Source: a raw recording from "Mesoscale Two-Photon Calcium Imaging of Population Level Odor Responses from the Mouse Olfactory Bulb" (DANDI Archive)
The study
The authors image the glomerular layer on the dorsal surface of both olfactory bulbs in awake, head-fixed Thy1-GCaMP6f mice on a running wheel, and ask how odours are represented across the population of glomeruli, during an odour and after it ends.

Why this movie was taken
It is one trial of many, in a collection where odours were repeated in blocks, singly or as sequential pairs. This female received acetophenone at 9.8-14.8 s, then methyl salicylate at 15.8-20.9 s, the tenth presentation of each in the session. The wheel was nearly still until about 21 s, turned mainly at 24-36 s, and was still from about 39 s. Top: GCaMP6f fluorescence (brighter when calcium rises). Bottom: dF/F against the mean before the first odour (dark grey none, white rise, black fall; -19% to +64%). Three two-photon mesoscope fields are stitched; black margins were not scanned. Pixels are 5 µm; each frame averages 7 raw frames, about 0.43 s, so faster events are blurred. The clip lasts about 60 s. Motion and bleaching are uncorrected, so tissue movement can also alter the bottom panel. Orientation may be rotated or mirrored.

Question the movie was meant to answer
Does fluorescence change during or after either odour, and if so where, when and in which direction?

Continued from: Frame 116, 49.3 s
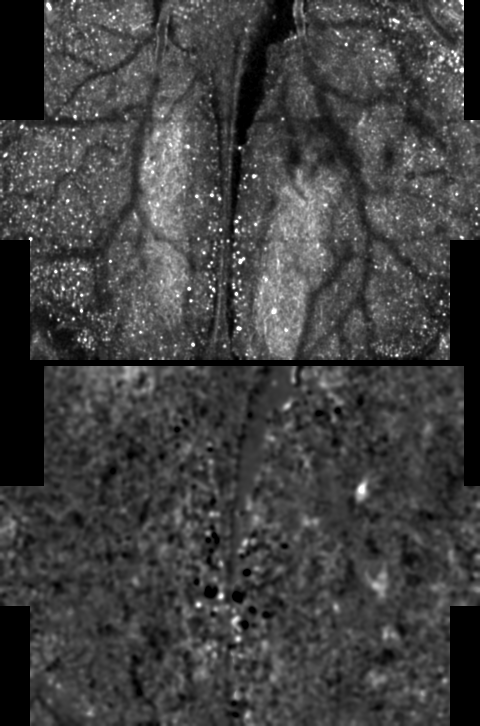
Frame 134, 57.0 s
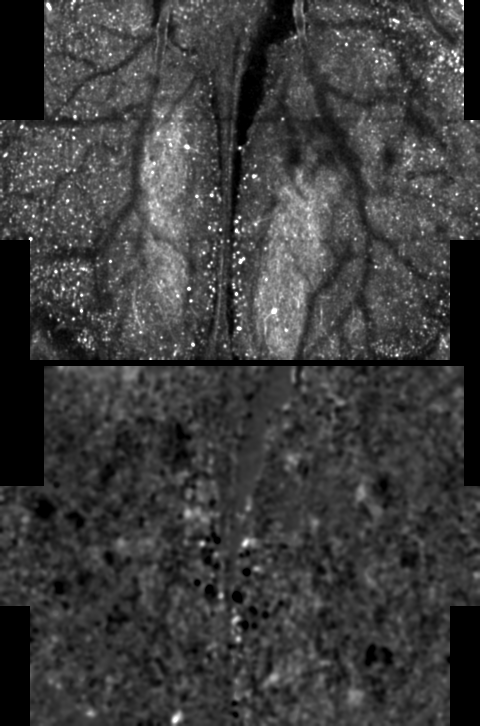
The resting bulbs' output neurons keep bursting briefly, sometimes sharing a burst across a few sites. In the bulb that carried the lateral shared burst, the small intense spot and two lateral patches lit at 49.3 s fade; the spot flashes again at 51.4 s, and spot and patches brighten together at 53.1 s. They then fade unevenly, and the spot returns weakly at 57.0 s. Shared breath-driven input or local coupling could link them. At 51.8 s a midline-side patch flashes here while the vessel-side patch that was active during running flashes in the opposite bulb, so some events may span both bulbs.

In that opposite bulb, the midline-band patch fires again at 49.7 s. A punctum and thin processes beside it light up at 52.7-53.5 s, probably a calcium transient in one cell and its dendrites, and a compact lateral patch flashes strongly at 56.1 s and is faint by 56.6 s.

A dark patch appears at 50.6 s, is absent from 51.8 to 54.4 s, and returns by 55.7 s; intermittent quiet or inhibition remains possible. A dark streak over one neuropil band lies along a filled process and lightens by 54.4 s with no measurable tissue shift, so changing dendritic calcium may explain it. Neither odour's map returns by 57.0 s, so no lasting after-response is evident.

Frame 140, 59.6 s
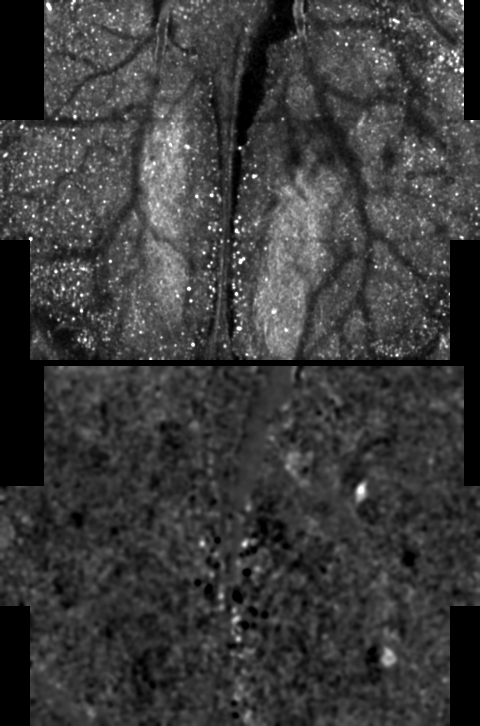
The output neurons end the trial still bursting at rest in both bulbs, and neither odour's map has returned almost 39 s after methyl salicylate. Two lateral patches in one bulb, dark at 57.0 s, light up at 57.8-58.3 s and fade by 58.7-59.1 s; both are below baseline again at 59.6 s. A midline-side area there also goes from dark to bright, peaking at 59.1 s and disappearing by 59.6 s. These reversals suggest that these late dark phases are mostly quiet below an active baseline, though inhibition could pace them.

In the opposite bulb, the small intense spot beside the large vessel fires at 58.3 and again at 59.6 s, almost lost between, and a compact lateral patch lights at 58.3-58.7 s. A midline-side patch there brightens with its counterpart at 59.1 s but outlasts it, so any shared drive, perhaps a breath, decays unevenly.

Slight darkening near one neuropil band at 59.1-59.6 s comes without movement and is within the usual fluctuation. In this trial, both odours gave sparse excitation that mostly ended with each odour, along with a broader fall in the neuropil bands and at some lateral sites while odour was present. One methyl salicylate site outlasted its odour by a second or two; nothing longer was evident.

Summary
In the olfactory bulbs, sensory axons excite the mitral and tufted cells of particular glomeruli, and interneurons shape that output. GCaMP6f reported calcium mainly in these output neurons. Before odour, they burst briefly at scattered sites, partly in step. Acetophenone excited a sparse set of sites in both bulbs from 10.3 s, while the neuropil bands flanking the midline and some lateral sites fell below baseline. Several excited sites weakened at 13.3 s and some rebounded; the steadiest fell to about a third by 15.4 s, soon after the odour ended. Methyl salicylate then excited a different, dominant midline-side site, probably one glomerulus, from 16.3 s; it was near baseline at 21.4 s, while a lateral site in the same bulb stayed active until about 22.7 s. The average signal of both bulbs rose by about 5% from 21.4 s, stayed up through running and fell to baseline as running ended (37.7-39 s). Local bursting continued through running and rest, with shared bursts at 36.4 and 53.1 s, probably from breath-driven input, intrinsic bursting or both. Running shifted the midline tissue by about 3 µm; most of this had eased by 59.6 s.

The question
The movie answers this largely yes, in both directions. Both odours raised fluorescence at sparse, compact sites: acetophenone in both bulbs (10.3-15.0 s), and methyl salicylate most strongly at one midline-side glomerulus (16.3-20.6 s). Falls also followed the odours. The neuropil bands of both bulbs dropped together, by about 8 and 5% at 10.7-12.4 s and less steadily, by 4-8%, around 17.1 and 19.3 s, without measurable tissue movement, and some lateral sites stayed dark through most of acetophenone. In another trial of this mouse with the same odours, comparable bands fell by about 12% during acetophenone and 4% during methyl salicylate, so odour-linked suppression is probable. Inhibition or reduced excitatory drive could cause it. After odour, most excitation ended within about half a second to a second; one methyl salicylate site outlasted its odour by a second or two. The diffuse rise from 21.4 s may be a response to running rather than to odour: it was absent after offset in that other trial, when the mouse stayed still. Later rises, including 36.4 s, resembled baseline bursting and reproduced neither map. Running and uncorrected motion limit what can be said after 23 s, and acetophenone's after-period is only one second.

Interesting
First, the broad fall in the neuropil bands while a few glomeruli were excited may reflect lateral inhibition of output-neuron dendrites, or loss of ongoing excitatory input; in other work, suppressed output cells usually also received less glutamate [PMC8059884]. I am fairly confident the fall is odour-linked but unsure of its cause. Imaging glutamate and calcium together in these dendrites would separate the two.

Second, the same resting sites burst repeatedly, sometimes together (36.4, 53.1 s), and two dark sites at 57.0 s lit up by 57.8-58.3 s. Breathing, intrinsic excitability or inhibition could pace them. Odour drive was uneven as well: several acetophenone sites faltered and rebounded, and methyl salicylate's main site swung between about 60 and 125% dF/F, dipping at 18.4 s together with a patch in the opposite bulb. I am confident of the recurrence and unevenness, and sniffing is a likely cause. Faster imaging with breath recording, then with a nostril blocked, would test this.

Third, methyl salicylate's main site had no equally strong partner in the opposite bulb. Its counterpart may lie outside the plane, or airflow may differ between nostrils. My confidence in a true asymmetry is low. Volumetric imaging and separate odour delivery to each nostril would test it.

